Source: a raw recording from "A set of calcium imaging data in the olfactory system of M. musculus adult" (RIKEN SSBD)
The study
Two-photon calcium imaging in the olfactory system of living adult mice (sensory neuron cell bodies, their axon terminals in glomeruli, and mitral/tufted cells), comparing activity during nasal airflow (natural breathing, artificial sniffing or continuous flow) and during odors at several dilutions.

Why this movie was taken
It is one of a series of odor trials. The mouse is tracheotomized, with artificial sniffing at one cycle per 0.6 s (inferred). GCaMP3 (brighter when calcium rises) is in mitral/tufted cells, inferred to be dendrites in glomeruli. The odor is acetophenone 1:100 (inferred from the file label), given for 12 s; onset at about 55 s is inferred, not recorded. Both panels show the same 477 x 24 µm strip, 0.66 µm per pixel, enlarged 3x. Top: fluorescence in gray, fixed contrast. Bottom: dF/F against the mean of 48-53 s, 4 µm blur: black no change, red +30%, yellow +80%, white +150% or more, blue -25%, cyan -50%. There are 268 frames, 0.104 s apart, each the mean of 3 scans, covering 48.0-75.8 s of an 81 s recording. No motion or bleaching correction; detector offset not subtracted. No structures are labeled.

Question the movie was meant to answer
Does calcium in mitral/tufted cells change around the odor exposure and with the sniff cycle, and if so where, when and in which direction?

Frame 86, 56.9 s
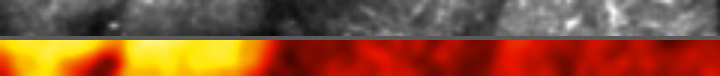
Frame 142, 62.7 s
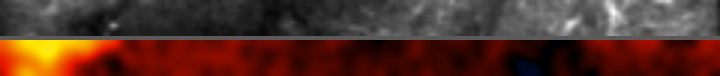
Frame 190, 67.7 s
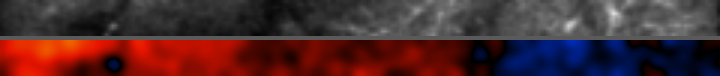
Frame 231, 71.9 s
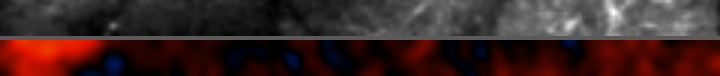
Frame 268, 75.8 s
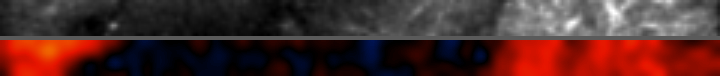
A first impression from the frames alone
Mitral/tufted tufts lose about one sniff's response near presumed odor end, then resume sniff-paced pulses. Seen: the kymograph has one nearly dark gap centered near 68.2 s. GCaMP3 falls from about 70% to under 10%, well below the 40-50% troughs just before and the roughly 30% troughs after. Pulses then return at 40-70% and weaken slowly. The bright glomerulus still peaks near 67.8 s, so airflow through the nose continued. Inference: the later activity is renewed drive, not a slow sensor tail, and the usual troughs must contain ongoing input because calcium can fall lower. Either valve switching briefly delivers clean air before residual odor returns, or offset inhibition silences one cycle. The notes report the same timing in three other trials, which fits either a device event or a reproducible circuit offset response.

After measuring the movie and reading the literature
One skipped sniff response at odor's end
In four of four trials from one field of view, a mouse olfactory-bulb glomerulus gave 20 sniff-paced responses to an odor, missed exactly one at about the time the 12-second odor should have ended, and then gave 12 to 14 more; whether odor itself was briefly missing or the nose or brain paused was not tested.

What would settle the cause could not be run: no odor or airflow trace accompanies the movies, no sensory-terminal or control movie was available, and the source paper could not be read. The pattern is shown; its mechanism is inferred.

In the left glomerulus (G1), mitral/tufted tufts barely follow plain airflow but pulse with every sniff once acetophenone arrives. In 4 of 4 trials G1 gives 20 pulses, misses one, and gives 12-14 more before the excerpt ends. The only long interval is 1.25-1.35 s, against a median of 0.62 s. Calcium falls to 3-5% above baseline, against troughs of about 30-40% before. Onset shifts by 0.73 s among trials, yet the minimum follows by 12.5-12.6 s each time. With a 12 s exposure, the skipped sniff is the one expected at odor end, though valve times are unknown. Averaging three scans or cutting out an excerpt cannot create this, and motion, repeated frames and saturation are negligible.

The right glomerulus (G3), which follows airflow before odor, keeps its rhythm through the gap in 4 of 4, so nasal flow did not stop. Its peaks do sag in 4 of 4, so a smaller flow change remains possible, as does loss of an odor component. The neighbor G2 rises clearly in two trials, marginally in one, and not distinguishably in trial 12.

The first reader was right that later pulses are renewed drive. Their spatial pattern resembles the odor pulses (r 0.88-0.91) more than pre-odor airflow pulses (0.41-0.68), although the weaker pre-odor map is noisier. One inference fails: the last pre-gap pulse falls just as earlier ones do, so ordinary troughs need not contain ongoing input. Equally, inhibition is not required, but inhibition blocking the next upstroke is not excluded.

I favor a one-sniff lapse in odor followed by residue (about 55%). Against it stand the undocumented plumbing it needs and the strong recovery. Offset inhibition or sensory-neuron silence is about 30%. Inhibition from G2 is disfavored by a weak correlation test and by trial 12.

The nearest paper opened, PMC6397952, reports mitral/tufted cells sensitive to concentration drops between sniffs; PMC3578271 reports offset-excited bulb neurons. What remains new is the single skipped response followed by resumed ones, in one glomerulus, one field and one odor dilution. It may be a delivery artefact that other users of such odor trials should check for.

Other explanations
1. Offset inhibition in the bulb or sensory-neuron silence, then renewed response (about 30%). For: G1 loses its pulse while G3 keeps one; G2 rises clearly in 2 of 4 trials. Against: not required by the decay shape, but the early fall cannot exclude inhibition that only blocks the next upstroke. Inhibition specifically from G2 is disfavored: detrended G1 trough and G2 mean correlate at +0.21 to +0.49 during odor (12 sniffs per trial, weak test), and trial 12 has a full gap without a distinguishable G2 rise.

2. Valve pressure or flow transient (about 8%). Against: G3 pulses keep their rhythm in 4 of 4. For: G3 peaks sag in 4 of 4, so a partial flow drop is not excluded.

3. Resumed G1 pulses are airflow responses enhanced after odor (about 6%). For: G3 pulses are larger after odor than before (about 25 against 17 units). Against: pre-odor G1 pulses are tiny and their spatial pattern matches less well.

4. Imaging or processing artefact (about 1%). Averaging 3 scans spans 0.1 s and cannot make a 1 s gap; excerpting starts 7 s before onset and ends 7 s after the gap; the fixed baseline and color scale affect percentages, not the missing pulse, which is also in the gray panel.

5. Slow sensor tail: excluded in 4 of 4, since calcium nearly reaches baseline and rises again.

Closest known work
Nearest opened: PMC6397952 (passages read). Same: mouse mitral/tufted cells change between successive sniffs when concentration falls, some OFF-like. Differs: awake spiking with measured odor steps; it equalizes flows to limit valve transients and checks odor with a PID, the control missing here. Left as new: a skipped response followed by 12-14 resumed ones in one glomerulus.
PMC3578271 (passages read): juxtaglomerular neurons with calcium increases at offset, like G2; no skipped sniff in passages read.
PMC3610170 (passages read): M/T GCaMP2, sniff-by-sniff habituation; offset responses linked to sniff bursts, whereas sniffing is fixed here.
PMC5719977 (passages read): mitral adaptation to background odor.
PMC9352350 (passages read): sensory input, artificial inhalation, acetophenone-sensitive glomerulus.
PMC4585128 (passages read), PMC8275716 (searched, no match), PMC11908152 (reference-list match only): nothing comparable found.

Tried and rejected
First reader's claim that ordinary troughs must contain ongoing input: the last pre-gap response falls over its first 3-4 frames like ordinary ones in 4 of 4 trials (main 65, 61, 54, 43 against mean 67, 61, 51, 40), so troughs can simply be cut short by the next pulse.
Lateral inhibition from G2: disfavored, by a weak test.
My own earlier statement that G2 rises clearly in three trials: narrowed to 2 clear, 1 marginal, 1 not distinguishable.
My earlier implication that the shape shows absent drive and not inhibition: narrowed; it shows only that inhibition is not required.
Fully stopped airflow: G3 continues.
Residual airflow bump in the gap: no consistent residual.
Automatic small-spot brightness check: invalid in trials 11 and 12, where the field is shifted and the window fell on G1; not used.

